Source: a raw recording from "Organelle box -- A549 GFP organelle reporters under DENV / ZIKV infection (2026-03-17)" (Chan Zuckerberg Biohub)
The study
Live A549 human lung adenocarcinoma cells, each well carrying one GFP-tagged organelle marker, were imaged in 3D on a spinning-disk confocal under four conditions: two uninfected wells, one with Dengue virus and one with Zika virus. The collection allows an organelle's appearance to be compared over time with and without infection.

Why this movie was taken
It is one uninfected control field (well B1) among 35 fields with this marker; nobody chose it for what it shows. Left: GFP-tagged NPM1, a nucleolus marker, as the archive's maximum projection, which may not span the whole cell depth; gamma 0.7, and the brightest parts can saturate. Right: label-free phase reconstructed from brightfield, one plane. Five frames, at 0, 6, 12, 18 and 24 h after the first frame; 0.353 µm per pixel. Contrast is fixed across the set; bleaching, drift and focus are not corrected. Cells can move, divide or detach unseen between frames, and fields of one well may overlap, so they are not independent replicates.

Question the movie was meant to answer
Without virus, what do the NPM1-GFP signal and the cells look like over 24 h, as a baseline for the infected wells?

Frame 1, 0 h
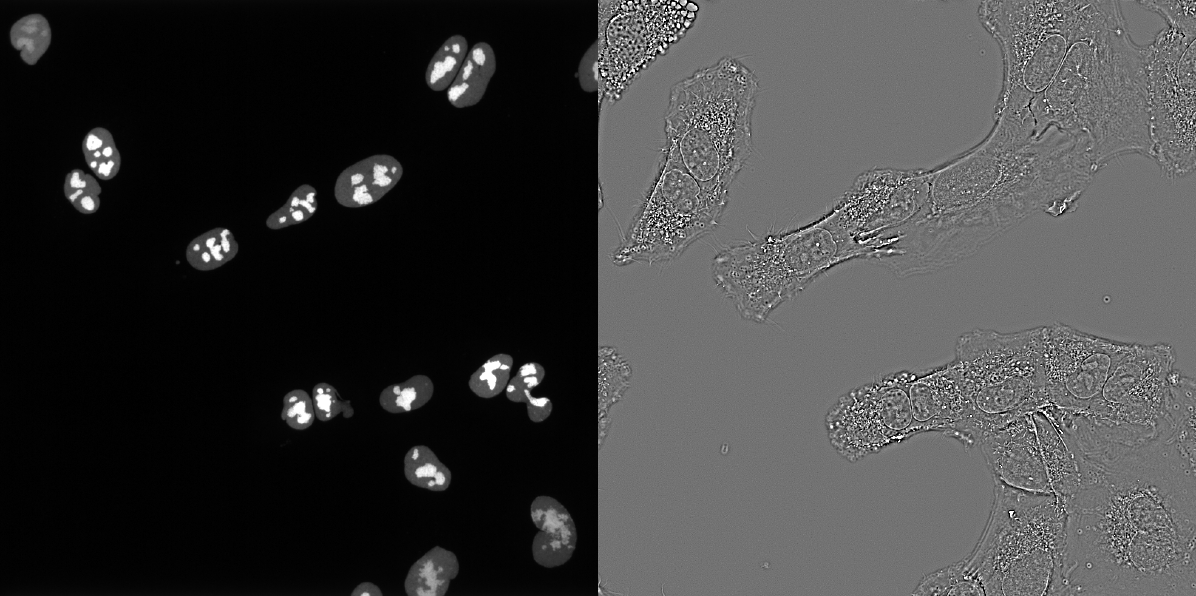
These A549 cells are adherent lung adenocarcinoma cells growing as small, sparse islands with free edges. Inside each nucleus, NPM1 marks the nucleolus, where ribosomal RNA is transcribed and assembled into ribosomal subunits. From other work, NPM1 is concentrated in the granular component, the outer layer where late assembly occurs. It forms a condensate with RNA and other proteins, exchanges with the nucleoplasm, and disperses or rounds up when rRNA synthesis or the cell cycle changes. This uninfected field asks how much that organisation varies over a day without virus.

At the start the cells look to be in interphase: most nuclei hold one to several intense, lobed nucleoli above a weaker nucleoplasmic NPM1 pool, while the cytoplasm is nearly dark. The irregular, fused-looking shapes fit active ribosome production, though they do not measure it. No condensed mitotic figure is evident.

The baseline is already uneven. Two large nuclei in the lower island have weaker, patchier nucleoli, yet their nucleoplasmic NPM1 is near the usual level; the one wholly in view carries about as much total signal as its neighbours, so broad, flat nuclei or weaker nucleolar retention fit better than low tag expression. Some nuclei are misshapen, one with a bleb and another curved around a gap, probably reflecting tumour-cell nuclear instability. A vesicle-packed cell at the field's corner keeps a strong nucleoplasmic pool, but its nucleolus is only about twice as intense as that pool, against about five times in most nuclei. NPM1 release into the nucleoplasm is a known stress response (PMC5133708), so this cell may be stressed. Closely paired nuclei may be recent sisters.

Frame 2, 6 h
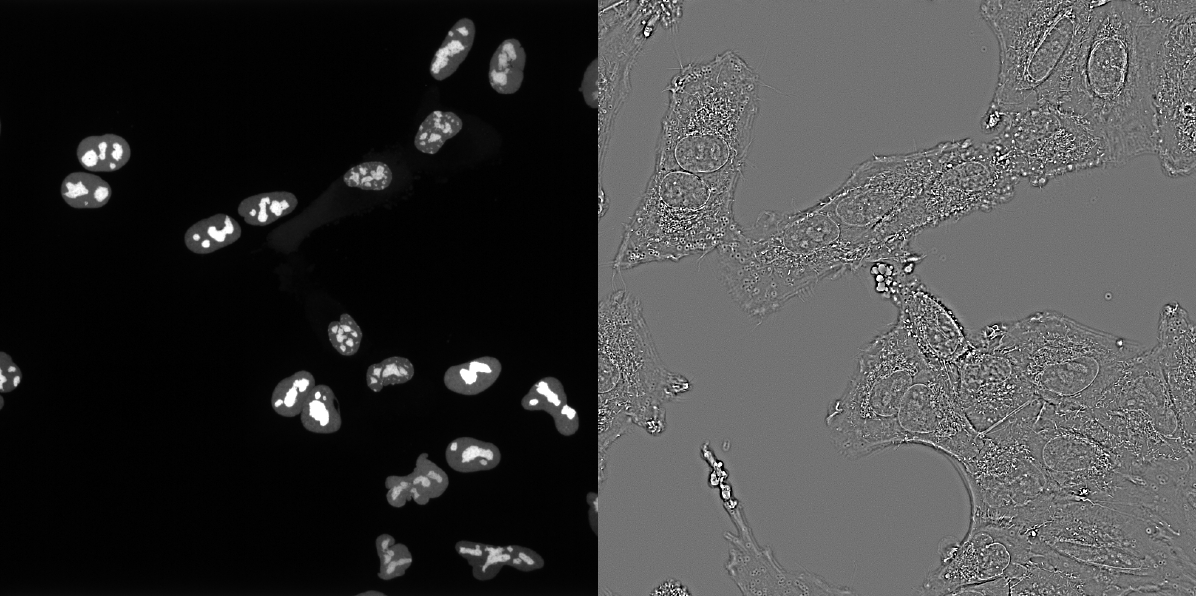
Some cells probably completed mitosis between these frames. Where one large nucleus lay in the middle chain, two smaller nuclei now sit apart, each with many separate nucleolar pieces and fine NPM1 specks, and faint NPM1 fills the surrounding cytoplasm. A similar pair, with weaker cytoplasmic signal, lies at the lower island's upper edge, probably from the single nucleus there before. In other cells, NPM1 disperses in mitosis, when rRNA synthesis stops, then re-enters daughter nuclei and gathers through prenucleolar bodies into nucleoli. These nuclei fit early G1, though division itself was not captured.

Elsewhere nucleoli remain intense and lobed. The earlier close pairs show no such reassembly, and they had none at the start either, so they were not fresh from division then. The former bleb is no longer visible; its nucleus instead has a small NPM1-free gap at the margin, bounded by a thin NPM1 strand, as if the bleb had been drawn back or rejoined. The curved nucleus persists. Three strongly distorted nuclei now occupy the lower island. Two have weak nucleoli and could be abnormal daughters of a large, weakly labelled nucleus seen there earlier, but lineage is uncertain; the third is elongated, with brighter branching nucleoli. The corner nucleus with poor nucleolar contrast has left view, its fate unknown.

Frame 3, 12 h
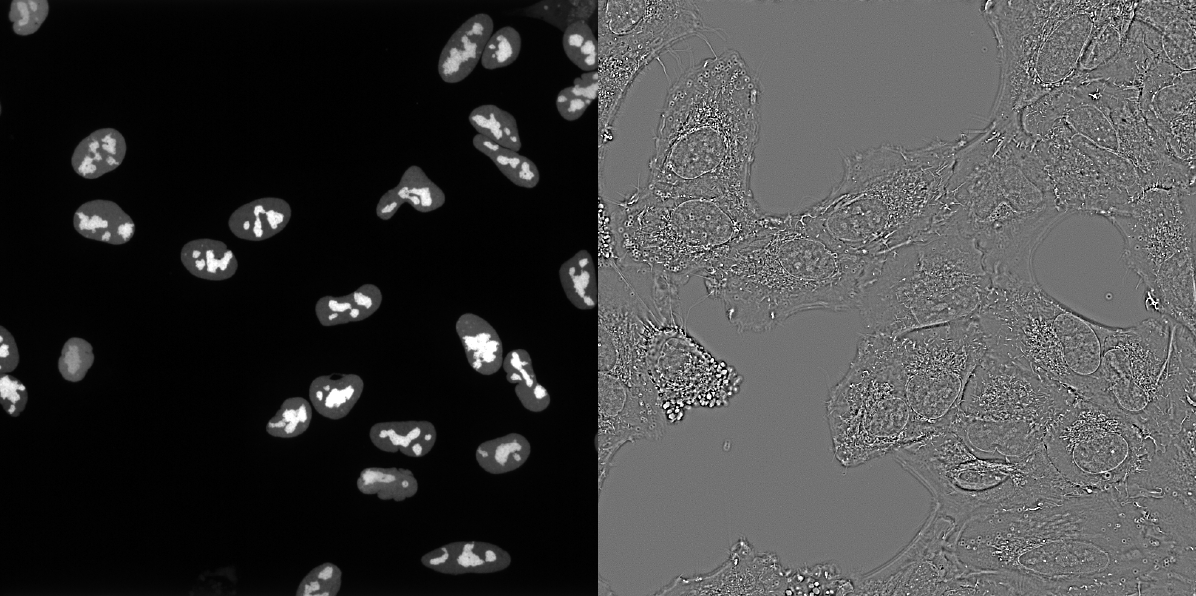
The nuclei that looked newly reassembled have probably moved into interphase. Where the speckled pairs lay in the middle chain and the lower island, nuclei now hold a few larger, joined nucleoli in a smooth nucleoplasm, and the faint cytoplasmic NPM1 there is gone. This supports the early-G1 reading: NPM1 import was probably completed as nucleolar fragments fused, although individual cells cannot be traced with certainty through six hours of movement. Faint cytoplasmic NPM1 at the upper right edge may mark another recent division.

The cells also spread and migrated, joining the middle chain and lower island into a sheet around a cell-free gap. The upper-left neighbours separated; their nuclei now cover roughly 20 to 40% more area and their nucleoli are less intense, which fits flattening better than loss of NPM1 from the nucleolus.

The lower-island nuclei now look less lobed, so that distortion may have been partly transient; a pinched nucleus persists nearby. The nucleus that once carried a bleb still has an NPM1-free gap at its margin, so that local defect has lasted hours. A vesicle-rich cell at the left keeps a strong nucleoplasmic NPM1 pool but a nucleolus only about twice as intense, possibly a stress response, showing that weak nucleolar retention occurs without virus. At the lower edge another vesicle-rich cell holds only faint NPM1 bodies and cytoplasmic signal, with no ordinary bright nucleus in view; it may be dying.

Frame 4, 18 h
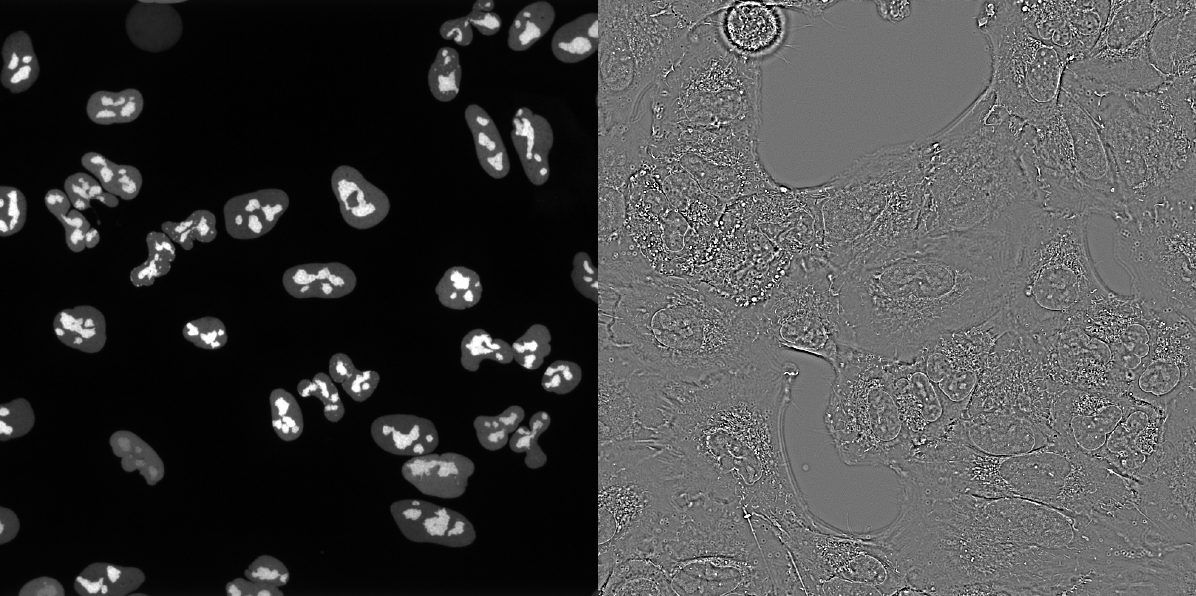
Several cells have probably divided since 12 h, and one is probably caught in mitosis. At the upper edge a cell has rounded up on thin retraction fibres, and its NPM1 is weak and even throughout, with no nucleoli. This fits mitotic dispersal, when rRNA synthesis stops, though its chromosomes are not resolved and a dying cell could also round up.

At three or four places in the left of the sheet and in the lower island where one nucleus lay before, a close pair of smaller, strongly lobed nuclei now sits; one pair replaces the nucleus with the marginal gap. Nuclei in view have risen from about 27 to about 42, so division, perhaps with cells moving in, is adding to the sheet. Some of these nuclei still carry fine NPM1 specks beside larger nucleoli, as expected when prenucleolar material is being gathered in early G1. Their cytoplasm is already nearly free of NPM1, so import is probably complete while the nuclei are still lobed. This strengthens the idea that lobing often follows mitosis. One lobed nucleus at the left trails a thin NPM1 thread, perhaps a leftover bridge.

Division and spreading have narrowed the gaps between cells. Vesicle-rich cells at the left surround lobed nuclei with well-defined nucleoli, whereas a well-spread cell below them has a nucleus with weak nucleolar contrast. Vesicles and poor nucleolar retention therefore need not go together.

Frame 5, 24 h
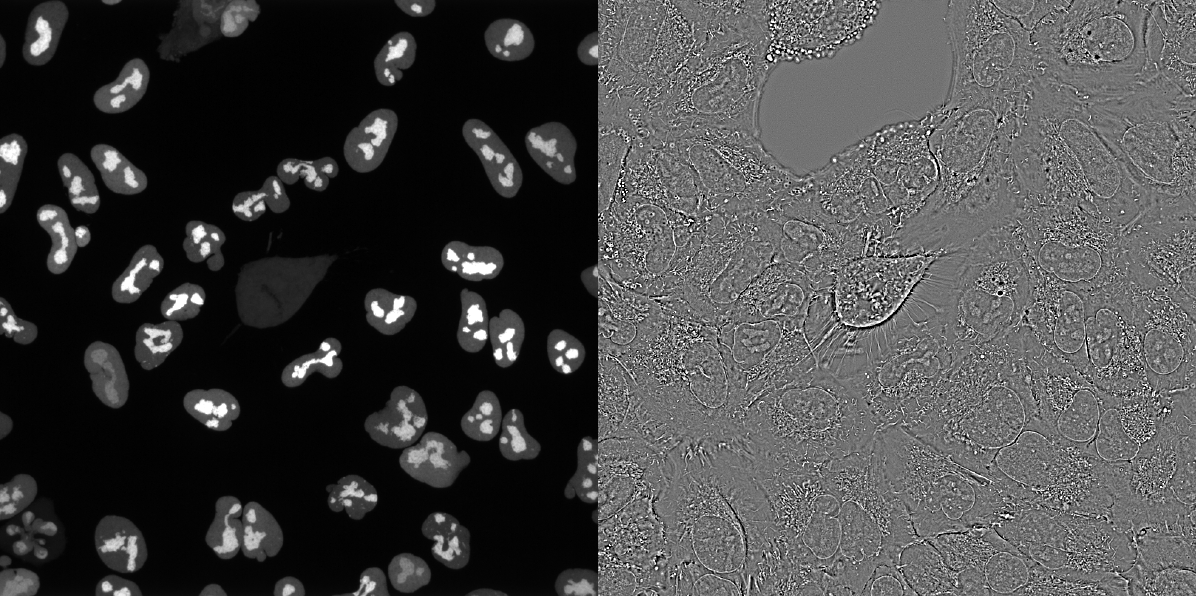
The clearest event is a second probable mitosis: a cell in the middle of the sheet has drawn in on retraction fibres, with NPM1 dispersed evenly through it and no nucleoli. An NPM1-poor bar about 11 µm long and 2 µm wide lies near its centre, probably a metaphase plate seen edge-on, which makes mitosis more convincing here than for the rounded cell at 18 h. That earlier cell's outcome is unclear. A vesicle-packed cell near its former site has cytoplasmic NPM1 about as strong as in the new daughters at 6 h, beside lobed, weakly contrasted nuclear material, which could mean mitotic exit or damage.

Elsewhere, fine NPM1 specks are scarcer and nucleoli are mostly large and joined, consistent with completed reassembly. Several nuclei without many specks are still deeply lobed, so lobing alone is not a reliable sign of recent division. A small NPM1-containing body beside one nucleus may be a micronucleus. In the lower-left corner, a cell with faint cytoplasmic NPM1 holds separate NPM1-containing lobes arranged like petals around a common centre, perhaps a multilobed nucleus re-formed after a faulty mitosis or a fragmenting one. A few nuclei elsewhere, in well-spread cells, keep a normal nucleoplasmic pool but weakly contrasted nucleoli, so poor nucleolar retention persists in the baseline.

Proliferation and spreading have closed most gaps. Thus nucleolar loss, cytoplasmic NPM1 and distorted nuclei all occur without virus.

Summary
NPM1 concentrates in nucleoli, where ribosomal subunits are assembled, and disperses in mitosis, when rRNA synthesis stops. At 0 h, sparse A549 islands held mostly interphase nuclei with intense, irregular nucleoli above a weaker nucleoplasmic pool. At 6 h, paired nuclei with many small NPM1 bodies, some with faint cytoplasmic NPM1, were probably early-G1 daughters rebuilding nucleoli. By 12 h, nuclei in those areas had fewer, larger nucleoli and a dark cytoplasm, as expected if the fragments had fused and NPM1 import was complete. At 18 h, a rounded cell without nucleoli was probably mitotic, and close pairs of lobed nuclei stood where single nuclei had been, suggesting several recent divisions. At 24 h, a second cell had dispersed NPM1 around a dark bar, probably a metaphase plate.

Nuclei in view, counting those cut by the field edge, rose from about 18 to about 55, and the islands merged into a nearly continuous sheet. That is roughly one and a half doublings, so cells may also have moved in.

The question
The movie answers it partly. Without virus, most cells in every frame keep NPM1 in discrete, often lobed nucleoli while the population grows and spreads. The typical nucleolus stays at least about five times as intense as its nucleoplasm throughout. The baseline nevertheless includes probable mitotic dispersal (18 and 24 h), fragmented nucleoli (6 h), faint cytoplasmic NPM1 (6, 12 and 24 h), lobed or curved nuclei (every frame), nuclei with weak nucleolar contrast but a normal or strong nucleoplasmic pool (0, 12, 18 and 24 h, with a partial one at the edge at 6 h) and vesicle-rich cells. Other uninfected fields also contain a few weak-contrast nuclei, and some show speckled daughters with cytoplasmic NPM1. None of these alone would indicate infection. Six-hour gaps hide divisions and deaths and prevent secure lineage tracing. Saturation and uncorrected bleaching or focus limit intensity comparisons. One field cannot give frequencies or well-to-well variation, and no infected cells are shown here.

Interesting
1. Probable daughters often have strongly lobed nuclei, but some lobing occurs without fine NPM1 specks, and the most speckled daughters at 6 h were not the most lobed. Slow nuclear rounding, segregation errors or crowding could explain it. The link to division is moderately supported, because several lobed pairs replaced single nuclei in place. Imaging every few minutes with histone and lamin markers would time rounding against division.

2. Some nuclei hold NPM1 poorly in the nucleolus while their nucleoplasm stays as bright as usual or brighter. Two adjacent large nuclei in the lower sheet carry similar total signal, yet at both 18 and 24 h one has the stronger nucleoplasmic pool and the weaker nucleoli. That argues for different NPM1 partitioning rather than low tag expression. Lower rRNA output, stress (NPM1 moves to the nucleoplasm in stressed cells, PMC5133708), cell-cycle stage or nuclear height could cause it. The variation is clear, its cause unknown. Lineage tracking with DNA content, total NPM1 staining and nascent-rRNA labelling would separate these.

3. The probable metaphase cell shows a dark bar without an obvious NPM1 rim, although nucleophosmin belongs to the coat of mitotic chromosomes, which Ki-67 organises (PMC4032110). Projected cytoplasmic signal could hide a rim, or little tagged NPM1 may bind there. Confidence is low. Single confocal slices with a DNA dye and endogenous NPM1 staining would test this.

